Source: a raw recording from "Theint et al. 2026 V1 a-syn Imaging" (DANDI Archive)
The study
The authors inject primary visual cortex (V1) of Thy1-jRGECO1a mice with either alpha-synuclein pre-formed fibrils, which seed aggregates, or a control solution, and image the awake mice through a cranial window over the following months, as a model of Lewy body dementia.

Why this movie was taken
It is one of many recordings of spontaneous or visually evoked activity, not chosen for what it shows. Mouse 967, awake and head-fixed, 5 months after injection; the file does not say which injection it got. Upper layers of V1; depth not given. Left panel: jRGECO1a fluorescence (brighter when neurons and their processes fire; it does not report aggregates). Right panel: same field as dF/F against each pixel's 30th percentile in the clip, black 0% to white +65%, smoothed; faint flickering grain is photon noise. By protocol, gratings in one of 8 directions were shown to the opposite eye for 1 s, with 3 s of gray between; onset times and directions are not in the file. 59.6 s excerpt, 150 frames, each averaging 4 raw frames (10 Hz), so 0.4 s apart; 1.1 µm per pixel. Frames rigidly aligned; motion in depth and bleaching are uncorrected.

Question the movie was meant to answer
How does neuronal activity in V1 behave while the mouse views drifting gratings, and does it differ with alpha-synuclein pathology?

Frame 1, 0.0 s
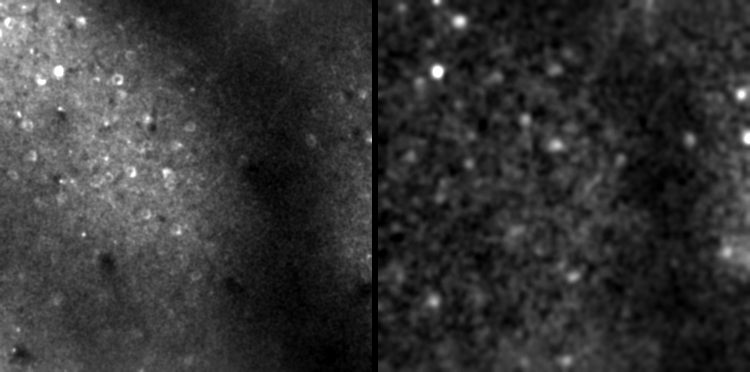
The tissue is upper-layer visual cortex in an awake mouse, where excitatory neurons sit in a dense mesh of dendrites and axons, the neuropil. When a neuron spikes, voltage-gated channels admit calcium, which binds jRGECO1a; fluorescence rises quickly, then halves in roughly 110-180 ms once firing stops in the published Thy1-jRGECO1a lines (PMC6181368), so a signal that lasts for several frames needs continued spiking. Many somata appear as rings because the indicator is largely kept out of the nucleus. The dark oblique band is probably the shadow of a large surface vessel, and the small dark spots are probably vessels in cross-section.

In healthy mouse V1, neurons tuned to different orientations are intermixed, so a grating should recruit a scattered subset, on top of activity that varies with arousal and running. The experiment asks whether seeded alpha-synuclein pathology changes this; here neither the injection nor the stimulus timing is known.

At this moment the network is in a shared rise: the neuropil stands about 10% above its baseline, more beyond the vessel, while only a handful of somata rise far above theirs. The strongest are one soma in the upper left of the brighter tissue and cells beyond the vessel. One frame cannot tell whether they are answering a grating or firing spontaneously.

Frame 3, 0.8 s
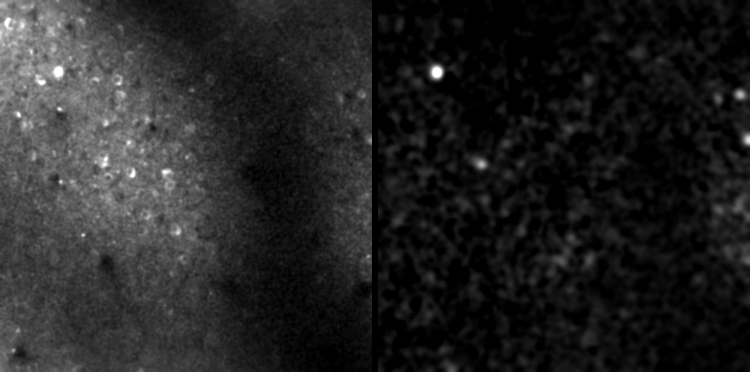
The network is settling: the shared rise in the neuropil falls from about 10% to under 2% above baseline within 0.8 s, leaving very few neurons clearly raised. Such a fall fits calcium being pumped out and released from jRGECO1a after a brief bout of input, probably the tail of a visual response or arousal fluctuation.

Individual neurons do not simply follow this decline. The upper-left soma stays far above its baseline, and two cells beyond the vessel remain active, one holding and one dimming. Because the indicator clears in a few hundred milliseconds at most, these cells are probably still spiking. Meanwhile, two neighbouring spots in the bright tissue rise at 0.4 s; one has faded by 0.8 s while the other persists, so new, sparse firing continues as the shared signal ebbs.

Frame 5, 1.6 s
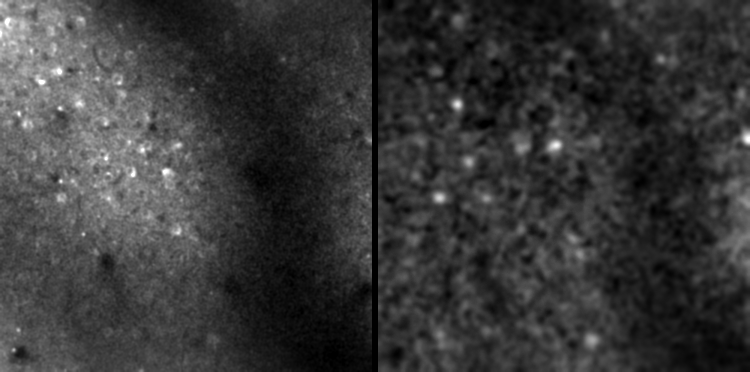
The network is entering a new bout of shared activity. The neuropil rises step by step to about 5% and then 12% above baseline, most strongly in the tissue beyond the vessel, as a scattered set of neurons rises above its own baseline. One soma near the vessel's edge climbs over both steps, while several others appear only at 1.6 s. Neuropil signal pools many dendrites and axons, so this probably reflects broad synaptic input, from a grating or a change in arousal, driving a minority of cells to spike.

Earlier activity does not simply continue. The upper-left soma falls at 1.2 s and has lost most of its signal by 1.6 s, so its firing has probably stopped or slowed and its calcium is clearing. One cell beyond the vessel also fades; its neighbour stays high. Fixed cells and capillaries keep the same appearance across both steps, so the rise is better explained by calcium than by movement of the brain.

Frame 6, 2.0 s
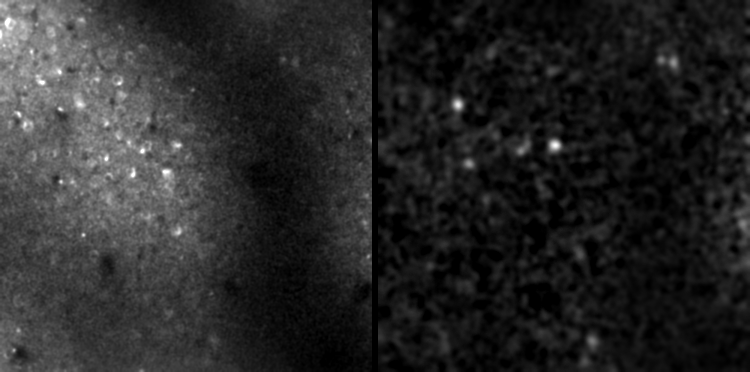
The shared signal collapses within 0.4 s, leaving a few neurons clearly above baseline. The neuropil falls from about 12% to 4% above baseline, and only a weakened patch lingers in the tissue beyond the vessel. This is what clearance alone could do: after visual responses, Thy1-jRGECO1a neurons in V1 lose half their signal in roughly 110-180 ms (PMC6181368), so input that stops abruptly should be mostly gone one frame later. Fixed cells and capillaries look much as before, which gives no sign that brain motion made the preceding rise.

Some neurons outlast the shared signal. The soma near the vessel's edge stays high, as does one farther into the bright tissue, so both are probably still spiking. By contrast, a spot in the bright tissue that appeared only at 1.6 s has vanished, as a brief burst would. Beyond the vessel, a cell strengthens beside a second weak one while its surroundings dim, probably through new firing.

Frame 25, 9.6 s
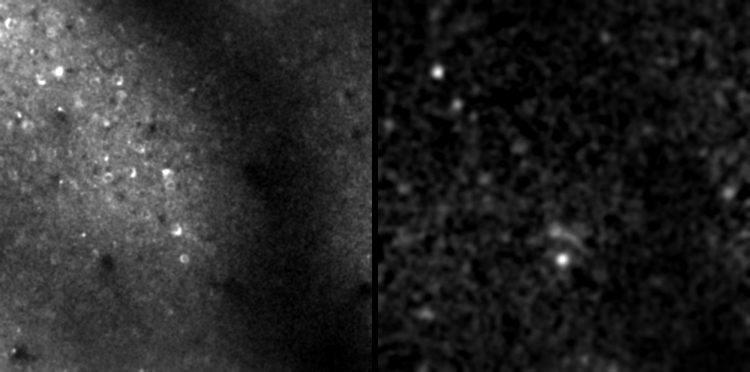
The network alternates between quiet spells and sparse firing carried by changing neurons. The neuropil falls to about 9% below its usual baseline by 3.2 s and 8% below at 5.6 s, with small recoveries between, then rises broadly at 8.4 s and has partly subsided by now. Many rings stay sharp through the dips, so reduced shared input is the likeliest cause.

Individual cells do not simply track this tide. The soma near the vessel's edge is silent by 3.2 s, whereas a ringed neuron beyond the vessel flares repeatedly from 4.0 s, peaks at 8.4 s, and is nearly gone by 9.2 s, as expected once spiking stops and calcium is pumped out. One cell in the bright tissue, active at 2.0 s, is active again. Now the filled upper-left soma from the start flares after weaker activity from 6.8 s onward, and a new ringed soma lights up below the bright tissue. The curved streak beside it could be an active dendrite or a capillary edge. Selective recruitment fits tuned or spontaneous firing alike.

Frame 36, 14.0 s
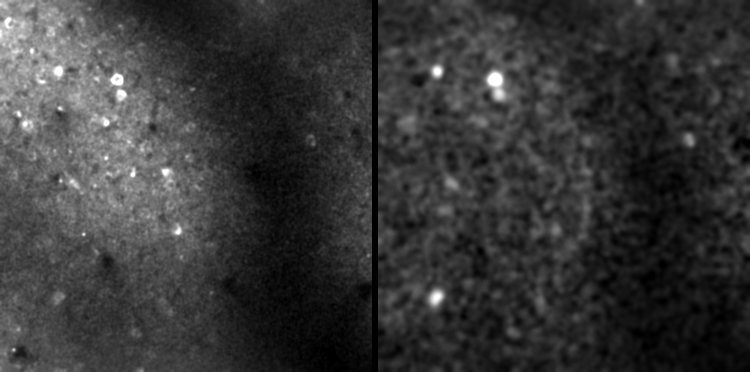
The network passes from shared input through a deep lull into a new bout of selective recruitment. The neuropil rises at 10.4 s, strongest beyond the vessel, then stays 4 to 6% below its usual baseline from 11.2 to 12.0 s while ringed somata remain visible, probably because synaptic drive has dropped. It recovers slightly by 12.4 s and is broadly raised, by about 12%, at 14.0 s.

Neurons rejoin at different times. The ringed soma below the bright tissue fades stepwise from 9.6 to 10.4 s, as clearing calcium would. The filled upper-left soma is back near baseline by 10.0 s, fires strongly at 12.8 s, sinks by 13.6 s and fires strongly again at 14.0 s, whereas its ringed neighbour flares alone at 10.8 s. The ringed neuron beyond the vessel peaks at 13.6 s. Two adjacent ringed somata in the bright tissue then flare within 0.4 s, as a burst would, and a cell in the lower left also rises.

Some rings fade and a streak appears at 14.0 s, so a small depth shift may add to this last rise.

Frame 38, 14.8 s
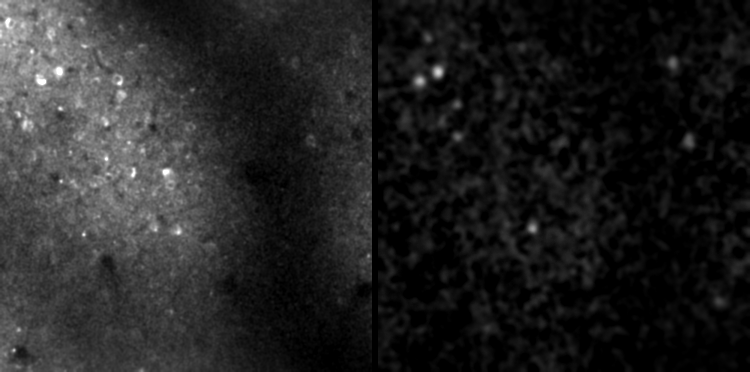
The network drops out of the shared bout: the neuropil falls from about 12% to 9% and then 2% above baseline by 14.8 s, probably because common synaptic or arousal-related drive has ebbed.

Cells do not fade uniformly. The two adjacent ringed somata and the lower-left cell each lose about two-thirds of their signal by 14.4 s, at a rate jRGECO1a clearance can explain, so they probably fired a brief burst and stopped. The filled upper-left soma drops sharply, then returns strongly by 14.8 s, while its ringed neighbour, near or below baseline at 14.0 s, rises at 14.4 s and holds. The 14.0 s streak has gone and a thin dark arc is visible again, so a small movement in depth may have helped, but the two neighbours change in different directions at different steps, which separate firing explains more simply.

One cell beyond the vessel stays raised throughout, and a soma low in the bright tissue stands out by 14.8 s. Sparse firing therefore continues as shared input falls.

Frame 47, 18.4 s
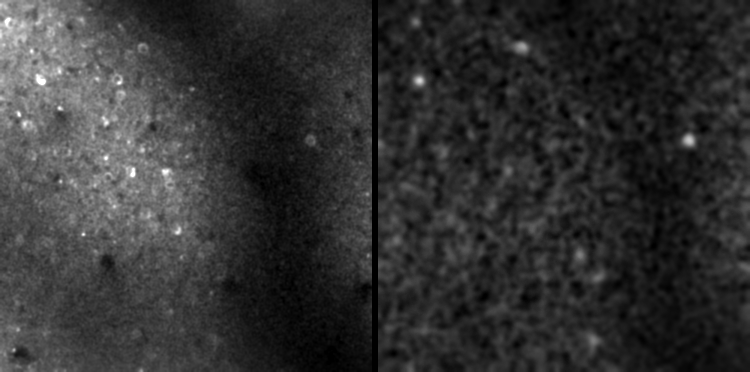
The network falls into another lull, then returns to shared activity with a changing set of neurons. Neuropil and most somata drop to about 7% below baseline by 15.2 s, partly recover by 16.8 s, dip at 17.2 s, then rise within 0.4 s; after a brief sag the neuropil is broadly raised at 18.4 s. This probably reflects synaptic drive ebbing and returning, from a grating or arousal.

Recruitment is selective. At 17.6 s one soma near the left margin and one below the bright tissue flare, then fade stepwise by 18.4 s, fitting brief bursts followed by calcium clearance. The ringed neuron beyond the vessel, only weakly raised at 14.8 s, is strong at 17.6 s, weaker at 18.0 s and strong again at 18.4 s, which fits two bursts. Near the upper vessel edge, one cell flares while its neighbour, weakly active earlier, dominates by 18.4 s.

The two bright upper-left neighbours both go quiet by 15.2 s. By 18.4 s the ringed one has returned strongly while the filled one stays at baseline, so they do not fire as a unit.

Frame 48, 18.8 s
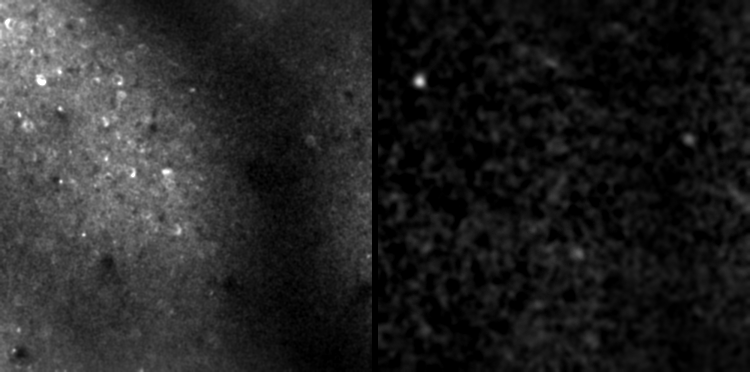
The network loses its shared activity again within 0.4 s: the neuropil falls from about 9% to 2% above baseline across the field, and most weakly active cells go with it. A sudden end to synaptic or arousal-related drive is enough to explain this, since jRGECO1a in these mice can clear most of its signal in that time (PMC6181368). Rings beside the active cells keep their form, which gives no sign of a depth shift.

The ringed upper-left soma stays strongly raised while its filled neighbour remains quiet. Holding its signal for a full frame as the surrounding neuropil empties means this neuron is probably still spiking. A soma low in the bright tissue also stays weakly raised. By contrast, the dominant cell near the upper vessel edge drops to baseline, and the ringed neuron beyond the vessel loses more than half its signal, as expected when their bursts end.

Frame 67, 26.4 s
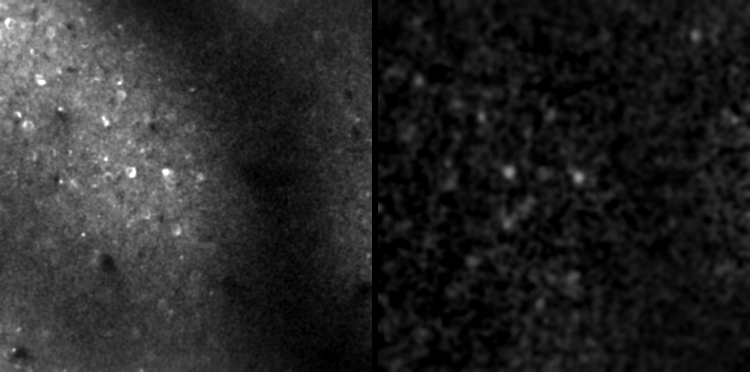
The network cycles through two lulls separated by a brief bout, and the firing neurons keep changing. By 20.0 s the neuropil and nearly all cells are at or below baseline, including the ringed upper-left soma, which fades stepwise over 1.2 s as its spiking stops and calcium clears.

The neuropil rises by 21.2 s, mainly in the bright tissue, and two lower-left somata and one beyond the vessel flare with it. It then plunges to about 7% below baseline at 21.6 and 22.0 s, before rebounding more widely at 22.4 s as a left-hand soma dominates and stays high until 23.2 s, fitting sustained firing. This turnover fits neurons with different tuning, or spontaneous bursts.

The soma near the vessel's edge flares at 23.6 s, and the neuropil subsides by 24.0 s, when the cell beyond the vessel returns weakly beside a streak. A left-margin soma fires strongly at 24.4 and 24.8 s and is weaker by 25.2 s. By 26.4 s a ringed soma and a neighbour toward the vessel have newly risen.

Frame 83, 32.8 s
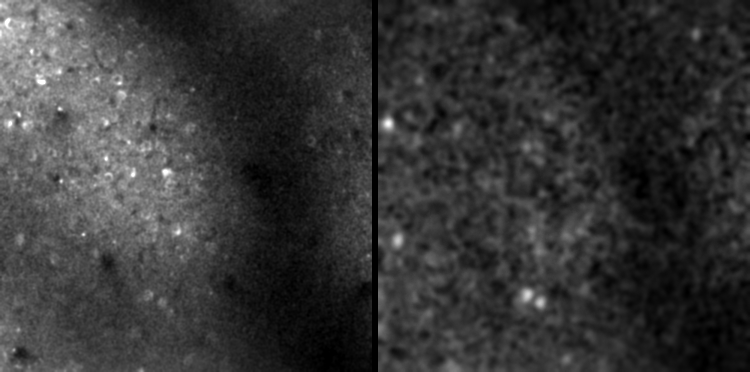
The network passes through selective bouts, an almost field-wide lull and a renewed shared rise. At 27.6 s one soma in the bright tissue fires strongly, fades, and fires again by 28.8 s. Of two cells active beyond the vessel, only one persists to 28.4 s, while a left-margin soma joins. A broader bout follows: at 28.8 s the neuropil is about 9% above baseline and the persistent cell beyond the vessel is intense, and the filled upper-left soma fires through 29.2 s. A lower-left soma flares at 30.4 s and is the main one left by 30.8 s.

From 31.2 to 32.0 s the diffuse signal sits 6 to 7% below baseline almost everywhere while many rings stay sharp. In such lulls the small, stable bright puncta keep their brightness although the neuropil dims, so a drop in synaptic drive fits better than weaker illumination or altered blood absorption, which would dim both.

By 32.8 s the neuropil is broadly raised. The left-margin soma flares again, a different lower-left soma joins, and two adjacent somata below the bright tissue, where signal was diffusely raised at 27.6 s, stand out. This return suggests recurrent recruitment, whether visual or spontaneous.

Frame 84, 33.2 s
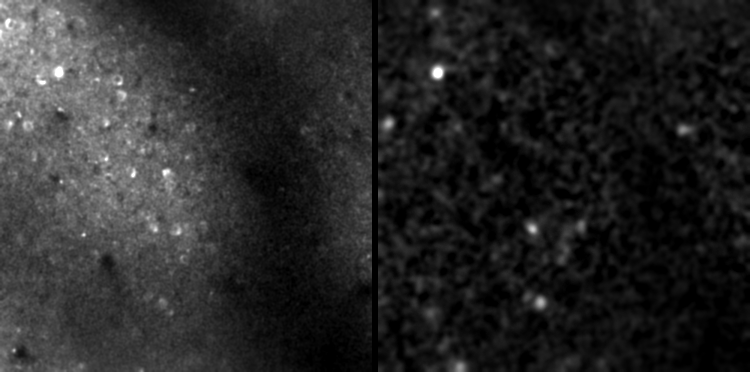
The network loses its shared rise within 0.4 s: the neuropil falls from about 12% to 4% above baseline across the field, leaving a scattered set of raised neurons, several of them different from before. Ebbing drive and normal jRGECO1a clearance can account for this. The left-hand cell of the pair below the bright tissue and the lower-left soma lose most of their signal, and a weak ring beyond the vessel fades as another cell appears close by, as expected when brief bursts end in some cells and begin in others.

The filled upper-left soma, indistinct at 32.8 s, is now intensely bright. The cells around it keep their form, so a strong burst is a better explanation than a steadily bright cell moving into focus.

The left-margin soma and the right-hand cell of the pair stay raised, probably through continued spiking, and a soma low in the bright tissue strengthens against the falling neuropil, which suggests new firing there.

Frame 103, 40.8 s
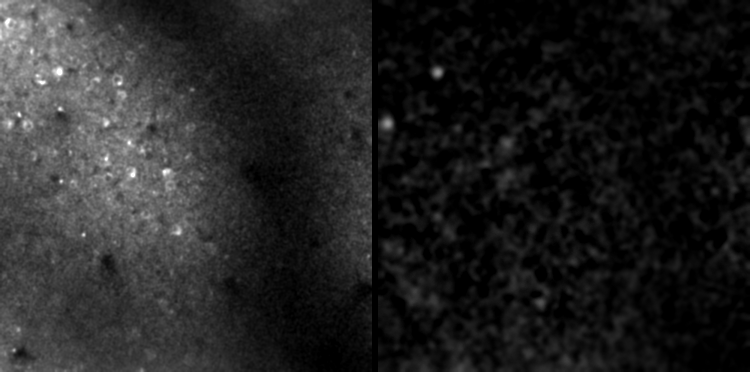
The network passes through changing sparse firing, short lulls and a shared rise, then settles with few active cells. At 34.4 s a soma in the bright tissue and a weaker left-hand soma flare beside the filled upper-left soma, then fade. Nearly the whole field is about 7% below baseline at 35.2 s, and at 35.6 s the lower-left soma becomes intense, followed at 36.0 s by a cell beyond the vessel.

The neuropil rises broadly at 36.8 s, mainly on the bright tissue's side of the vessel, with several other somata. It falls about 7% below baseline nearly everywhere at 39.6 s while rings stay sharp, so ebbing drive is the likeliest cause. The lower-left soma reappears above baseline even then, suggesting firing independent of the shared signal.

The left-margin soma and the right-hand cell of the lower pair also recur, the latter only faintly by 40.8 s. The filled upper-left soma stays intense until 34.4 s, is silent by 35.2 s, fires again at 35.6 s, is indistinct at 36.8 s and returns in further flares from 38.0 s, as repeated bursts would.

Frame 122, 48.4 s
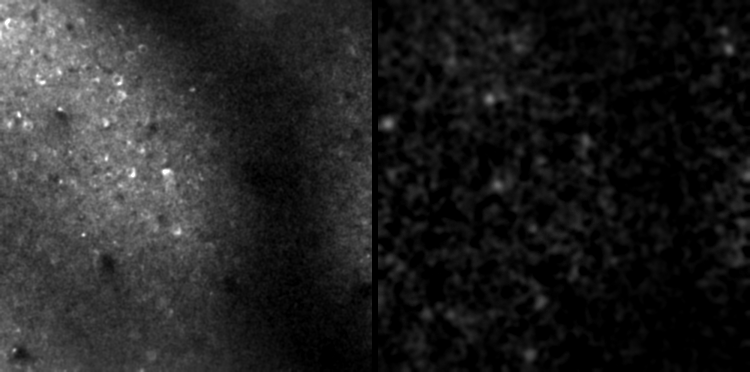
Two neighbouring neurons fire one after the other as the network recovers from a lull and settles into weak, shifting activity. By 42.0 s nearly the whole field is below baseline while rings stay visible, with only the left-margin soma still weakly raised. The neuropil rebounds within 0.4 s, to about 7% above baseline at 42.4 s, mainly on the bright tissue's side of the vessel, probably because synaptic drive has returned, and is already ebbing by 43.2 s.

The ringed upper-left neuron climbs to a flare at 43.2 s while its filled neighbour is dim; by 44.8 s it is a ring again and the neighbour is intense. Other nearby cells keep their form, so separate bursts fit better than a focal shift. The filled soma fades by 46.0 s as calcium clears, and both neighbours are raised together at 46.8 s, so they need not take turns.

Below the bright tissue, a local patch and several somata are raised between 43.2 and 44.8 s, perhaps through shared local input. A lower-left soma flares at 47.6 s and the left-margin soma at 48.0 s; by 48.4 s only scattered weak signals remain.

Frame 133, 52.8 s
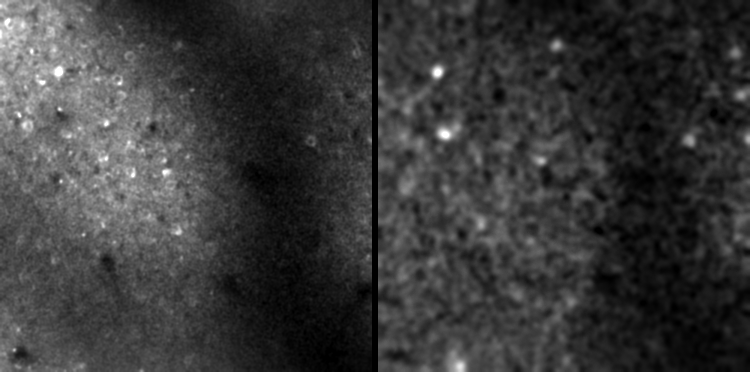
The network sinks into one of its deepest lulls, then rebounds into broad activity with a few strongly active neurons. The neuropil is raised by 7 to 8% at 49.2 and 49.6 s, drops, partly recovers at 50.4 s, and lies 9 to 10% below baseline at 51.2 and 52.0 s with a brief return to baseline between. Rings stay sharp and stable bright puncta do not dim with the neuropil, so ebbing synaptic drive is likelier than lost focus, weaker illumination or blood absorption. The lower-left soma flares strongly at 51.6 s and is still raised at 52.0 s when almost everything else is dark, best explained by its own spiking.

The upper-left neighbours fire separately again: the filled soma is moderately raised at 49.2 s and intense at 49.6 s, the ringed one flares at 50.4 s, and the filled one is intense by 52.8 s.

By 52.8 s the neuropil is raised by about 13%, mainly on the bright tissue's side of the vessel, as another bright-tissue soma and a ring beyond the vessel appear. Returning visual or arousal drive is the likeliest cause.

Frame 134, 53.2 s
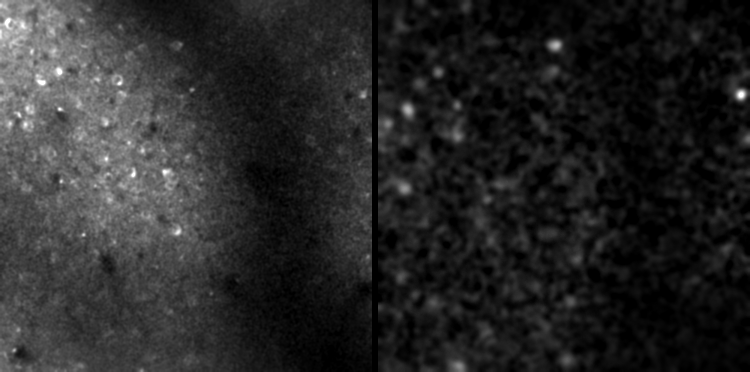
The network loses the shared rise within 0.4 s, leaving a small and partly different set of raised neurons. The neuropil falls from about 13% to 4% above baseline across the field, a drop that stopped input and ordinary jRGECO1a clearance can produce. Fixed cells and vessels match from one moment to the next about as well as usual, so there is no clear sign of a depth shift.

The filled upper-left soma falls from intense to weak, and the bright-tissue soma and the ring beyond the vessel lose most of their signal, as neurons would after brief bursts. The ringed upper-left neighbour stays near baseline, so it does not take over from the filled one this time.

Against this fall, the cell near the upper vessel edge stays raised and slightly strengthens, which supports continued spiking. One cell farther beyond the vessel brightens clearly, and two left-hand somata newly stand out, probably through new firing. A cell at the lower-left edge persists, but weaker.

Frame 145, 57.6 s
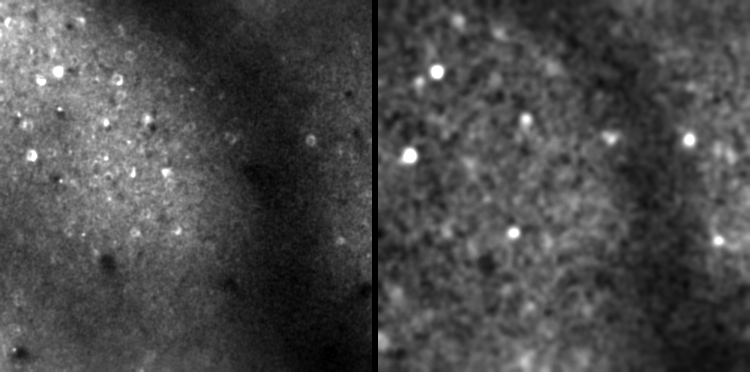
The network sinks to its quietest state of the clip so far, then swings into its strongest shared rise, drawing in several neurons at once. Neuropil is already below baseline at 54.0 s, recovers to about 8% above it at 54.4 s, and by 56.0 s nearly the whole field is about 10% below baseline while rings stay sharp. Synaptic drive has probably ebbed, since stable bright puncta do not dim with it as they would under weaker illumination or stronger blood absorption.

One soma in the bright tissue flares from 54.0 s, peaks at 54.4 to 54.8 s and fades by 55.6 s, fitting a burst followed by calcium clearance. At 56.0 s only an adjacent soma is clearly raised; by 56.8 s the lower-left soma dominates.

By 57.6 s neuropil has risen about 21% above baseline on both sides of the vessel. A left-hand soma active at 54.8 s and the filled upper-left soma are intense, with cells beyond the vessel. Visual or arousal drive could recruit them, although some altered rings suggest a little movement too. The filled soma's ringed neighbour is raised at the same time, so the two are not mutually exclusive.

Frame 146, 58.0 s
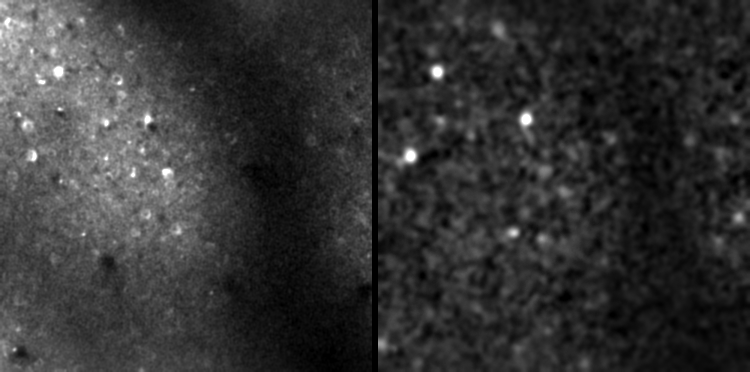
The network's strong shared rise halves within 0.4 s, while three neurons stay high. Neuropil falls from about 21% to 10% above baseline on both sides of the vessel, so shared input is still raised; calcium clearing from jRGECO1a after the drive peaks is enough to explain this pace. The ring and the lower cell beyond the vessel lose most of their signal, and the filled soma's ringed neighbour dims. Some rings also change shape, so the mouse may have moved slightly; a movement could displace the brain and raise arousal together.

The filled upper-left soma and the left-hand soma remain intense, best explained by spiking that has continued into this moment. The bright-tissue soma beside a small dark vessel strengthens against the decline, suggesting new or accelerating firing. The cell low in the bright tissue weakens, as a neuron whose burst has ended would.

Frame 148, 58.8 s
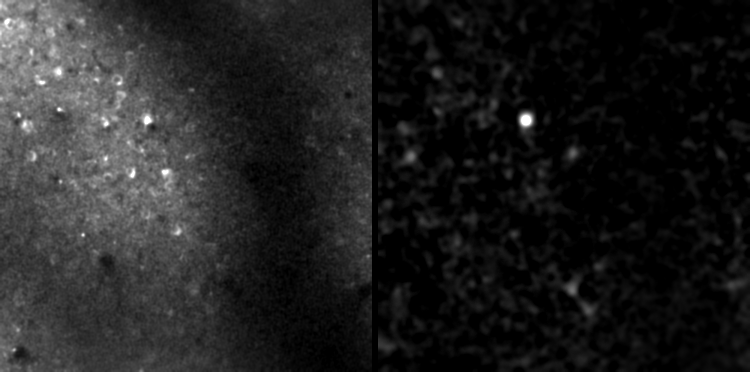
One neuron keeps a high calcium signal while the network around it sinks back. The bright-tissue soma beside the small dark vessel is still climbing relative to its surroundings through 58.8 s, although neuropil falls in two steps from about 10% above baseline to baseline itself. Because jRGECO1a clears within a few hundred milliseconds, a signal held this long needs continued spiking, which strengthens the case for new firing at 58.0 s.

The filled upper-left soma and the left-hand soma instead lose more than half their signal by 58.4 s, then fade more slowly. Their firing has probably slowed, and calcium clearance can explain the pace. The left-hand soma is reduced to a partial ring and another ring low in the bright tissue disappears, so a small movement may also contribute.

The further fall by 58.8 s fits waning shared drive. A faint branched streak below the bright tissue could be an active dendrite or a capillary edge.

